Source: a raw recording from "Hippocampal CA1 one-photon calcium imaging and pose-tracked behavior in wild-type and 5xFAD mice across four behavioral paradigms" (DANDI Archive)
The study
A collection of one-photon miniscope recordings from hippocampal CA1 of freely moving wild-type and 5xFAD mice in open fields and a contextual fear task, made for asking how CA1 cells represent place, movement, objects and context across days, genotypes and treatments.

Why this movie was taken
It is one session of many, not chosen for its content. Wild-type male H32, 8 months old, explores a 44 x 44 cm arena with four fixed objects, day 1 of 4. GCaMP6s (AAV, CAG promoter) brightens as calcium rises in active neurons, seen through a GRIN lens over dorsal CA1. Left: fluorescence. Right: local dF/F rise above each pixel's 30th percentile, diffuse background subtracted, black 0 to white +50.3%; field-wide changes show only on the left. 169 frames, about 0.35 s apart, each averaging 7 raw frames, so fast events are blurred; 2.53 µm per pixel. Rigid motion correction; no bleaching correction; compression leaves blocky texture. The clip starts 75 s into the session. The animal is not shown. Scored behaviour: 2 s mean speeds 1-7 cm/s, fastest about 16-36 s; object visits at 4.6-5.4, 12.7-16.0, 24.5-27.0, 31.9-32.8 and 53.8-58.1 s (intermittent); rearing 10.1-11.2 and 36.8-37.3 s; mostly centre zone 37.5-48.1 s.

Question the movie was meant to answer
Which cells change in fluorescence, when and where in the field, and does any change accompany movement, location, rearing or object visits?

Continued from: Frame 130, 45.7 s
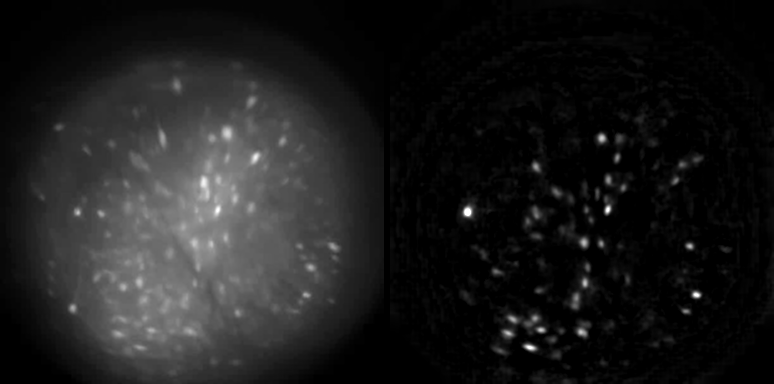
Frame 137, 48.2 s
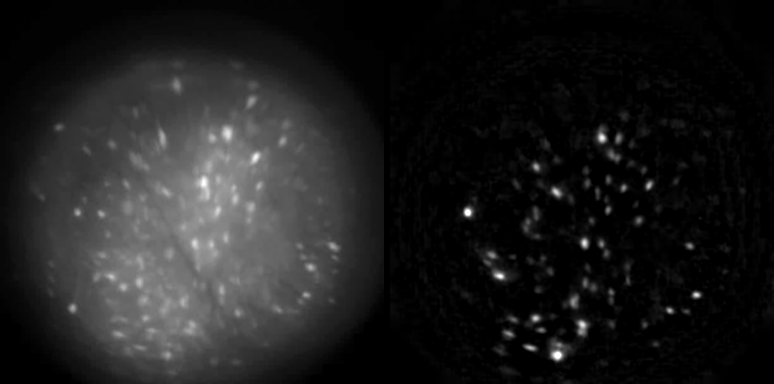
CA1 does not fall quiet after the abrupt recruitment; it keeps much of that set lit and adds stronger bursts one by one. A left-central soma jumps by 46.1 s, peaks around 46.4-46.8 s, then declines slowly, the shape of a burst followed by calcium clearance. A vessel-side soma and a lower-left one peak with it and also fade, at slower rates of their own. The first upper soma, active at centre entry, brightens again to about 47.1 s. The pair toward the upper right and the strong soma below the very bright central cell dim. The recruitment may have been one brief event for most cells, since slow clearance alone can keep them lit, but the later onsets need further input.

A second wave follows near the end of centre-zone occupancy (48.1 s). A lower-edge soma, weak at 46.8 s, dominates by 47.5 s; an elongated left-lower signal also rises then and sharpens into a strong soma by 47.8 s, while several small central-right cells brighten. The mouse is still moving at only about 1 cm/s, so these onsets precede any fast movement; a small change of place or internally driven firing fits, with no visit or rear scored, but the vessel's sharper outline leaves a focus shift possible for the weaker cells.

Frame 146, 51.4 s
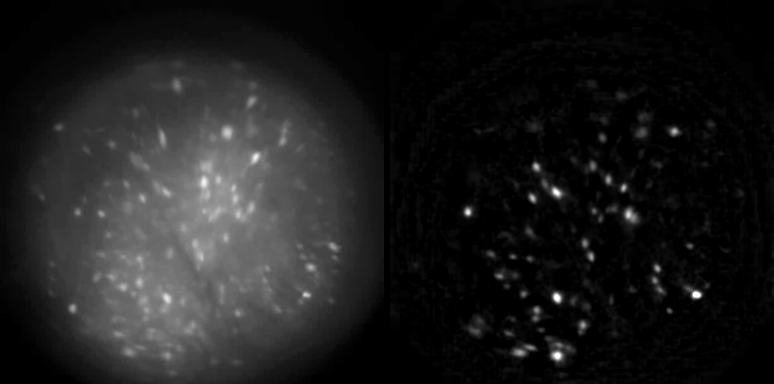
CA1 turns over again after the mouse leaves the mostly-centre period (48.1 s) for a corner and then the wall, first through one repeatedly firing neuron, then a new scattered set. An already lit lower-right cell strengthens in steps from 48.5 s, peaking at about 49.6 s, and a thin process lights beside it from 49.2 s. The process, probably a dendrite, peaks at 49.6-50.0 s and loses about a third of its signal by 51.4 s, while the soma loses about a tenth. This repeats the order seen in the earlier right-side cell and fits faster calcium clearance in thin branches.

The left-lower soma and many small central-right cells dim, consistent with their bursts ending. An upper-right cell rises from 49.6 s. By 51.0 s a soma left of the vessel has jumped from almost nothing at 50.3 s, clear in raw fluorescence too, while an upper-left soma re-brightens. A right-central patch appears at 51.0 s and sharpens by 51.4 s, probably closely packed neurons.

No visit or rear is scored, and the next contact is over two seconds away, so a new place is plausible. The lower-edge soma fades only slightly, which slow clearance could explain.

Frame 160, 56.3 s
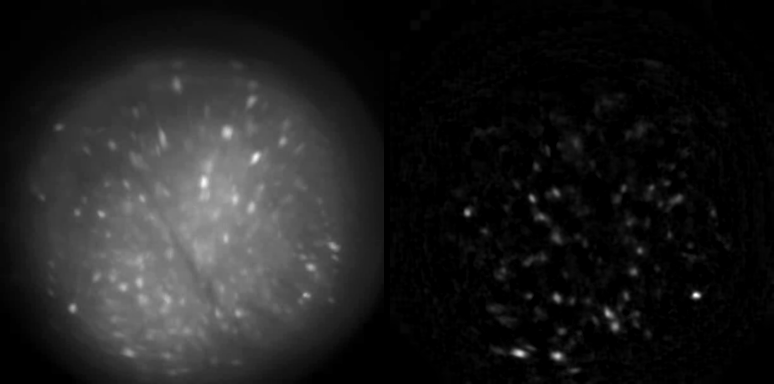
CA1's scattered set winds down as the mouse reaches an object (intermittent visit from 53.8 s), leaving slowly fading neurons and a small local recruitment. The soma left of the vessel that jumped at 51.0 s fades smoothly through 56.3 s, as one burst followed by calcium clearance would, while the right-central patch is largely gone by 53.1 s. A cell above that soma rises by 53.1 s, before contact, and fades over the next two seconds, as after a short burst. A lower-edge soma climbs through 52-53.5 s, also before contact.

Beside the vessel's lower end, a soma faint at 53.5 s jumps at 53.9 s, within a sample of scored contact, and remains lit; a neighbour just below joins by 55.6 s. Contact, approach or place could drive them. The lower-right cell and the other lower-edge soma, active before the visit, dim slowly, so contact cannot explain their onset and no further firing is needed to keep them lit.

Several weaker right-side signals appear by 55.6 s, but central cells blur and the vessel sharpens in raw fluorescence, so a focus shift may contribute to these and to the late dimming.

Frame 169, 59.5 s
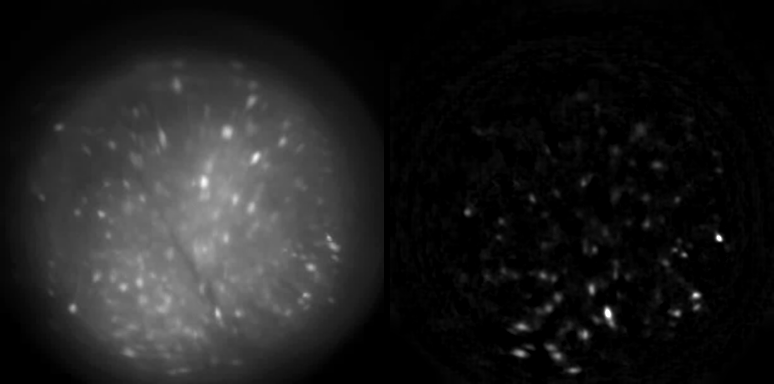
CA1 condenses into a few strong bursts late in the object visit, then recruits a new lower-field set as the visit ends (58.1 s). The soma at the vessel's lower end, modestly lit since 53.9 s, jumps near the top of the dF/F range between 56.7 and 57.4 s, while its lower neighbour does not follow. The right-margin cell and the one inward of it, barely visible at 56.3 s, rise together from 56.7 s, just before contact resumes (57.1 s), repeating their joint jump at 8.1 s. Lower-edge cells brighten too. Raw fluorescence shows these rises, so they are real bursts. Place by the wall, approach or posture could drive them. All then decline, the inward cell fastest, consistent with calcium clearance.

From 58.8 s, a soma above the vessel-end cell, a lower-left group and a neighbour beneath the long-active lower-right cell brighten; departure or a new place fits. The lower-edge somata and lower-right cell continue to dim. Across the clip, visits and rears mostly bring different subsets, and no population response to an object or to rearing emerges. The vessel-end cell stepped up near three of five contacts with this object, weakly at one, but it was also active at other times; place coding remains plausible but untested.

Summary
CA1 pyramidal neurons combine entorhinal and CA3 inputs under local inhibition, so only a sparse subset fires at a time. GCaMP6s turns each burst into a fast rise, usually under half a second, and a slow decay. Here the decay constant was typically 2-7 s and differed between cells, up to 10 s or more, while repeated bursts of one cell tended to decay alike. Long-lasting signals therefore often need no continued firing; only further rises or plateaus show it. Over the minute, CA1 never fell silent, but its active subset kept changing. Scattered lower-field cells were lit at 0.0 s. Neurons joined one after another from 17.0 to 24.8 s, first in walking at 4-6 cm/s and then at about 1 cm/s, with close neighbours beside the vessel exchanging dominance. One right-side neuron, with its probable dendrite, rose from 25.9 s, peaked near 29.4 s and faded slowly for over ten seconds. A new set switched on at 37.9-41.5 s, as the mouse slowed in the centre zone, and about fifteen cells started together at 45.0-46.1 s. Late in the last object visit, the vessel-end and right-margin cells jumped (57.0-57.4 s), followed by a lower-field group (59.5 s).

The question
Partly. The movie shows clearly which cells changed, when and where: compare 0.0, 19.8, 28.0, 41.5 and 59.5 s. Active cells were scattered, and even neighbours had separate onsets, so a spreading wave is unlikely. The clearest link to behaviour is the diffuse background: it was high at 16-36 s, dipped when the mouse slowed at 22-25 s, and fell by about 30% from 35 to 43 s at near-standstill, then partly recovered (correlation with 2 s speed about 0.7). The same link appears in three other recordings of moving mice, weakly in a fourth, and not in a nearly motionless session. Bright resting cells lost much less contrast than the background, so dimmer illumination alone does not explain it; neuropil and out-of-focus activity probably do. Numbers of new somatic onsets did not follow speed. Objects and rears brought mostly different subsets, several starting beforehand. The vessel-end cell stepped up near three of five contacts with one object (15.4, 53.8, 57.1 s), which is suggestive only. Place coding is plausible, but only zones are scored and events are too few.

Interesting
1. The right-margin cell and a soma about 100 µm inward were lit together at 0.0 s and jumped together at 8.1 s and again at 56.7-57.0 s, each time with the mouse by a wall. They may share a place-related input or belong to one cell's processes. The joint timing is convincing, the interpretation is not. Test: map both against tracked position across all four days and compare their co-activity with shuffled data.

2. Probable dendrites faded before their somata in two neurons (30.1-33.3 s and 50.0-53.0 s). Thin branches may clear calcium faster, or dendritic spike invasion may weaken during sustained firing. Confidence is moderate, because focus and background could contribute. Test: two-photon imaging of soma and dendrite together, with controlled spike trains.

3. The recruitment at 45.0-46.1 s, without a scored visit or rear and at about 1 cm/s, is the tightest cluster of onsets, though only slightly beyond chance. It could be ripple-related, a synchronous ensemble outside ripples, as reported in new environments (PMC12517686), or partly a focus change. Confidence is low. Test: record the local field potential alongside unaveraged imaging, and use a calcium-independent fluorophore to measure focus shifts.

